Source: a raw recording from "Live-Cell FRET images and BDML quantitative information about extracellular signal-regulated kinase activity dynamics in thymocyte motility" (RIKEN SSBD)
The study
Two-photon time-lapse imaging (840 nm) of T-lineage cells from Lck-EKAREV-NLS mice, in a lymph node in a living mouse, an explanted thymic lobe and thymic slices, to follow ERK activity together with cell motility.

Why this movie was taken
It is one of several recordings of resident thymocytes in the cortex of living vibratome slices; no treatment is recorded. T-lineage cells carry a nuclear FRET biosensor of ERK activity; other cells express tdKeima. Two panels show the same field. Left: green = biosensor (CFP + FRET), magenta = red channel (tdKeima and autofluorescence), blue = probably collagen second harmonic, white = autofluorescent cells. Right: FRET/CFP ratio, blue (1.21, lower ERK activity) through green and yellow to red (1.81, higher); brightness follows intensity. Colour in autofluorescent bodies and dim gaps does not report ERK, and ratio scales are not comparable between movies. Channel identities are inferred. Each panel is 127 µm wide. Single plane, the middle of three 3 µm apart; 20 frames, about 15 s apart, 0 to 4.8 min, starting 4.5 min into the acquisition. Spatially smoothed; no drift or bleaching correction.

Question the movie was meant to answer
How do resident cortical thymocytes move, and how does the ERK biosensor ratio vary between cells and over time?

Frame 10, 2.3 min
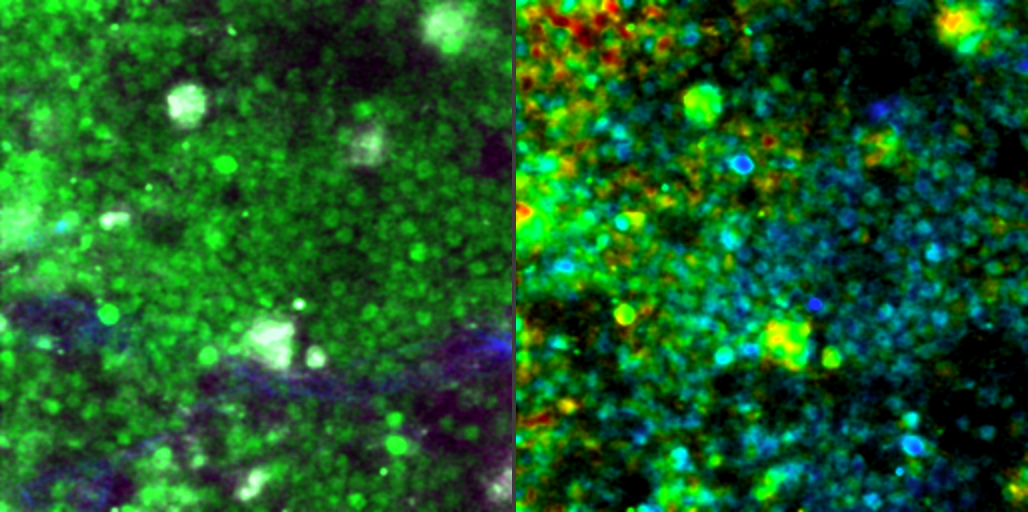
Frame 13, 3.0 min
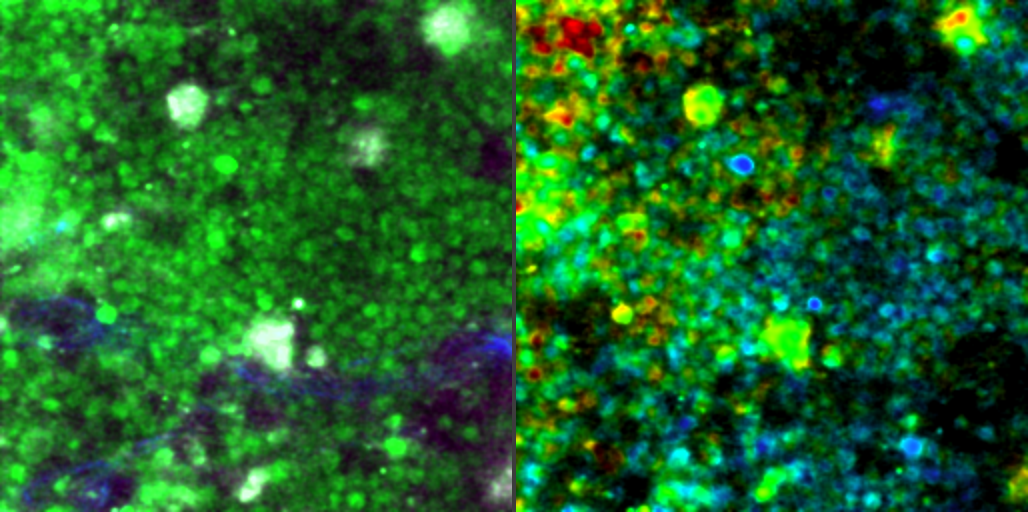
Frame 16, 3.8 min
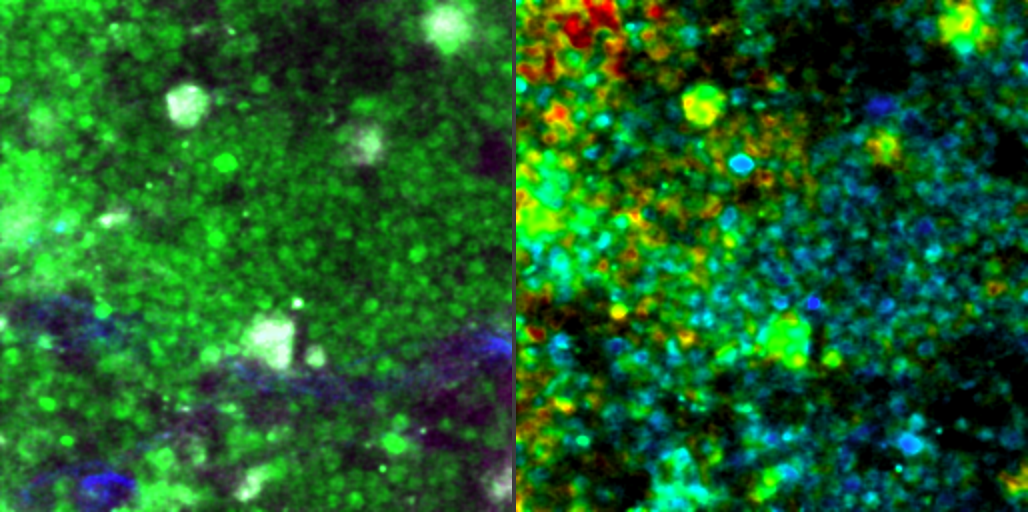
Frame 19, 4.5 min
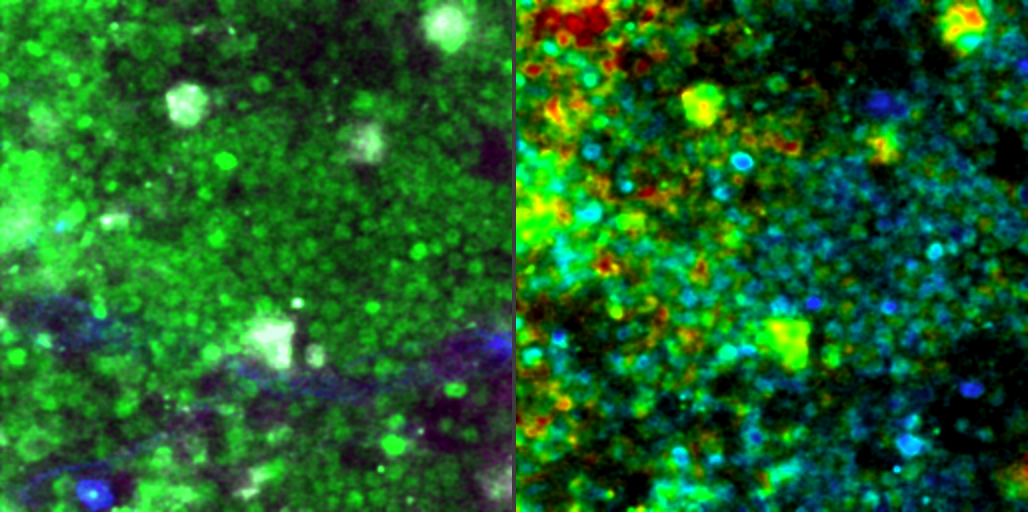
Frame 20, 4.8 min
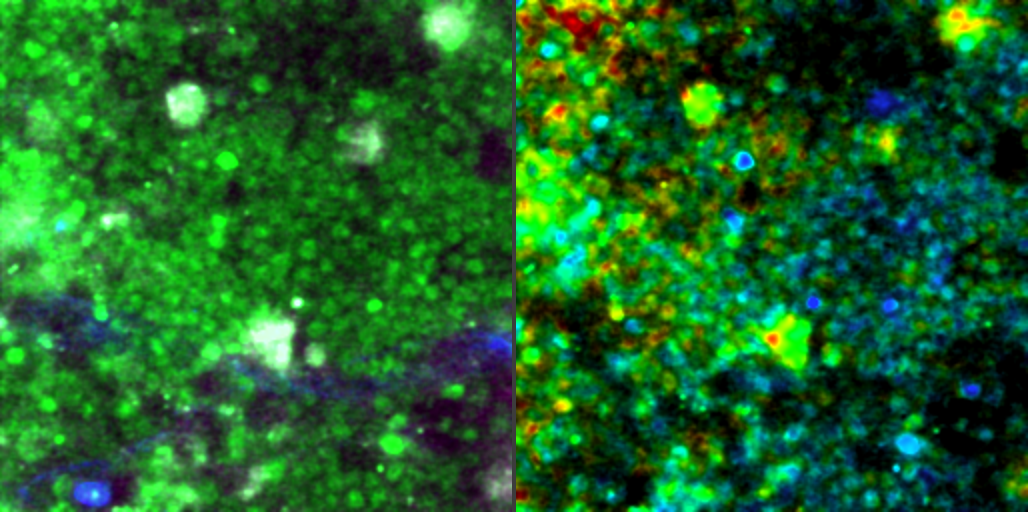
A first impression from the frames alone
A bright compact body appears in the collagen-assigned channel within one frame and then stays. Seen: only faint strands lie there at 3.5 min; a bright arc appears at 3.8 min and becomes a compact body about 8 µm across from 4.0 min, which then hardly moves. The strand and autofluorescent bodies do not shift. Established: second harmonic depends on ordered fibres and their orientation. Inference: a fibre could tilt into the plane, but rapid rounding followed by arrest suits a cell with short-wavelength autofluorescence entering a collagen-lined space, perhaps a vessel or perivascular gap. It could be a non-T cell that neither label marks.

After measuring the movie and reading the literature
A blue-only body arrives beside thymic collagen
In one living mouse thymus slice, a single cell-sized object visible only in the channel thought to show collagen appears as a crescent, becomes round about 4 µm away by the next frame 15 seconds later, and then stays nearly still; the movie cannot say what it is.

What this object is could not be tested: neighbouring planes, excitation tuning, polarisation and staining were unavailable, and the blue filter is unknown. It is also one object, in one of four movies.

That something happened is clear. In the cortex of this thymic slice a collagen strand runs above a gap poor in labelled T cells. For fifteen frames the gap holds a dim blue blob with a small green dot. In frame 16 a bright crescent, 14.7 by 3.9 µm, lies over the blob and the dark space to its right; in the four remaining frames there is a round body 7.5-8 µm across that moves only 0.3-0.8 µm per frame. The step is about 7 and then 16 standard deviations above earlier signal, and no other place among 1444 grid sites shows one so large. The field does not shift and few pixels are clipped. Smoothing may round the outline but cannot make the step.

The first reader proposed a cell entering a collagen-lined space. Movement is supported: 57% of the crescent lies outside the later body, and those pixels return to baseline as the neighbouring site fills, while the summed signal stays nearly constant. That is relocation and shape change of one object, not a fibre tilting or a resident cell brightening. Arrival in the plane before frame 16 was not seen, and the resident blob's blue-only area was already drifting up, which keeps a small place for change in situ.

Short-wavelength autofluorescence is not established. In frame 17 the body adds 124 units of blue, 2.6 of green and nothing in red, like a collagen patch and unlike a white autofluorescent body. The missing red is awkward for a nucleated non-T cell, which should carry tdKeima, although red is faint in this display. An unlabelled leukocyte is possible, since mouse granulocytes have been distinguished by two-photon autofluorescence with bands including 396-452 nm. A red cell, which would lack both labels, or debris that scatters like collagen also remain. That the gap is a vessel is inferred only from its strand and dark interior.

The same search finds nothing lasting in the other three movies. The parts of the source paper that could be read do not mention it. The nearest paper opened followed autofluorescent immune cells among collagen in the cornea, at longer emission wavelengths. What is left as new is a single blue-only sighting in thymus. The adjacent planes and the rest of the acquisition are the first place to look.

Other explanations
1. Free debris or a fragment producing second harmonic, tumbling and settling (about 15%). For: collagen-like signature, cut slice, one event. Against: smooth filled round body; a flake rotating from edge-on could still do this, and conserved total signal does not exclude it.
2. Red blood cell displaced in a vessel (about 10%). For: expects neither label; edge-on to face-on gives crescent then disc. Against: 7.5-8 µm and a 14.7 µm crescent are large for a mouse red cell (about 6-7 µm, established knowledge), though blur and motion during the scan inflate both. My searches found nothing settling its emission at 840 nm.
3. Resident blob lighting up in place through death, redox change or photodamage (about 5%). For: blob and dot were there before and its blue-only area drifted up beforehand. Against: most of the crescent lay outside the final body and went dark as the site filled.
4. Collagen fibre tilting into plane (about 3%). For: same colour signature. Against: filled round body, unmoved strand. Polarisation untested.
5. Processing or acquisition artefact (about 2%). Single plane, spatial smoothing, no projection or temporal averaging stated in the record. Smoothing can round and enlarge the outline but cannot create the step or its persistence. Excerpting matters: planes 3 µm away and other times are missing, so earlier presence out of plane is possible and remains compatible with the best explanation.

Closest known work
Nearest: PMC3197633 (opened, keyword passages): unlabelled autofluorescent immune cells followed by two-photon microscopy (710 and 826 nm) among collagen fibrils shown in blue, some entering lymphatics; mean stromal speed about 9 µm/min. Same: label-free moving cells beside collagen. Differs: inflamed cornea in vivo, vessels labelled, migrating cells detected at 450-580 nm rather than only in the collagen channel. Left as new: one object in thymus whose signal is confined to the collagen-assigned channel.
PMC12162169 (opened, keyword passages): review of immune-cell autofluorescence including two-photon blue bands; no matching thymus event in the passages read.
PMC11293686 (opened, keyword passages): intravital two-photon imaging of mouse thymus with vessels and a blue autofluorescence channel; returned passages describe no such object.
PMC6277225 (opened, keyword passages): source study; autofluorescent dendritic cells detected in the green and red filters.
PMC7612579 (not opened, abstract): eosinophils colonise the damaged thymus; biology only.

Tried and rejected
The first blue-only detector was flawed: it fired wherever green dipped. It was replaced by one requiring both blue excess and blue rise. Drift, field brightness and clipping were tested and rejected as causes. In-place brightening was tested by comparing blue beneath and beside the crescent, then by pixel sets and total signal, and is disfavoured. An apparent gain of signal from frame 16 to 17 was a masking effect; the fixed box shows none. The green-dot rise is local to the dot (+54 near it in frames 19-20), but its earlier fluctuation (119-194) prevents attributing it to the event. Searches on red-cell emission settled nothing.

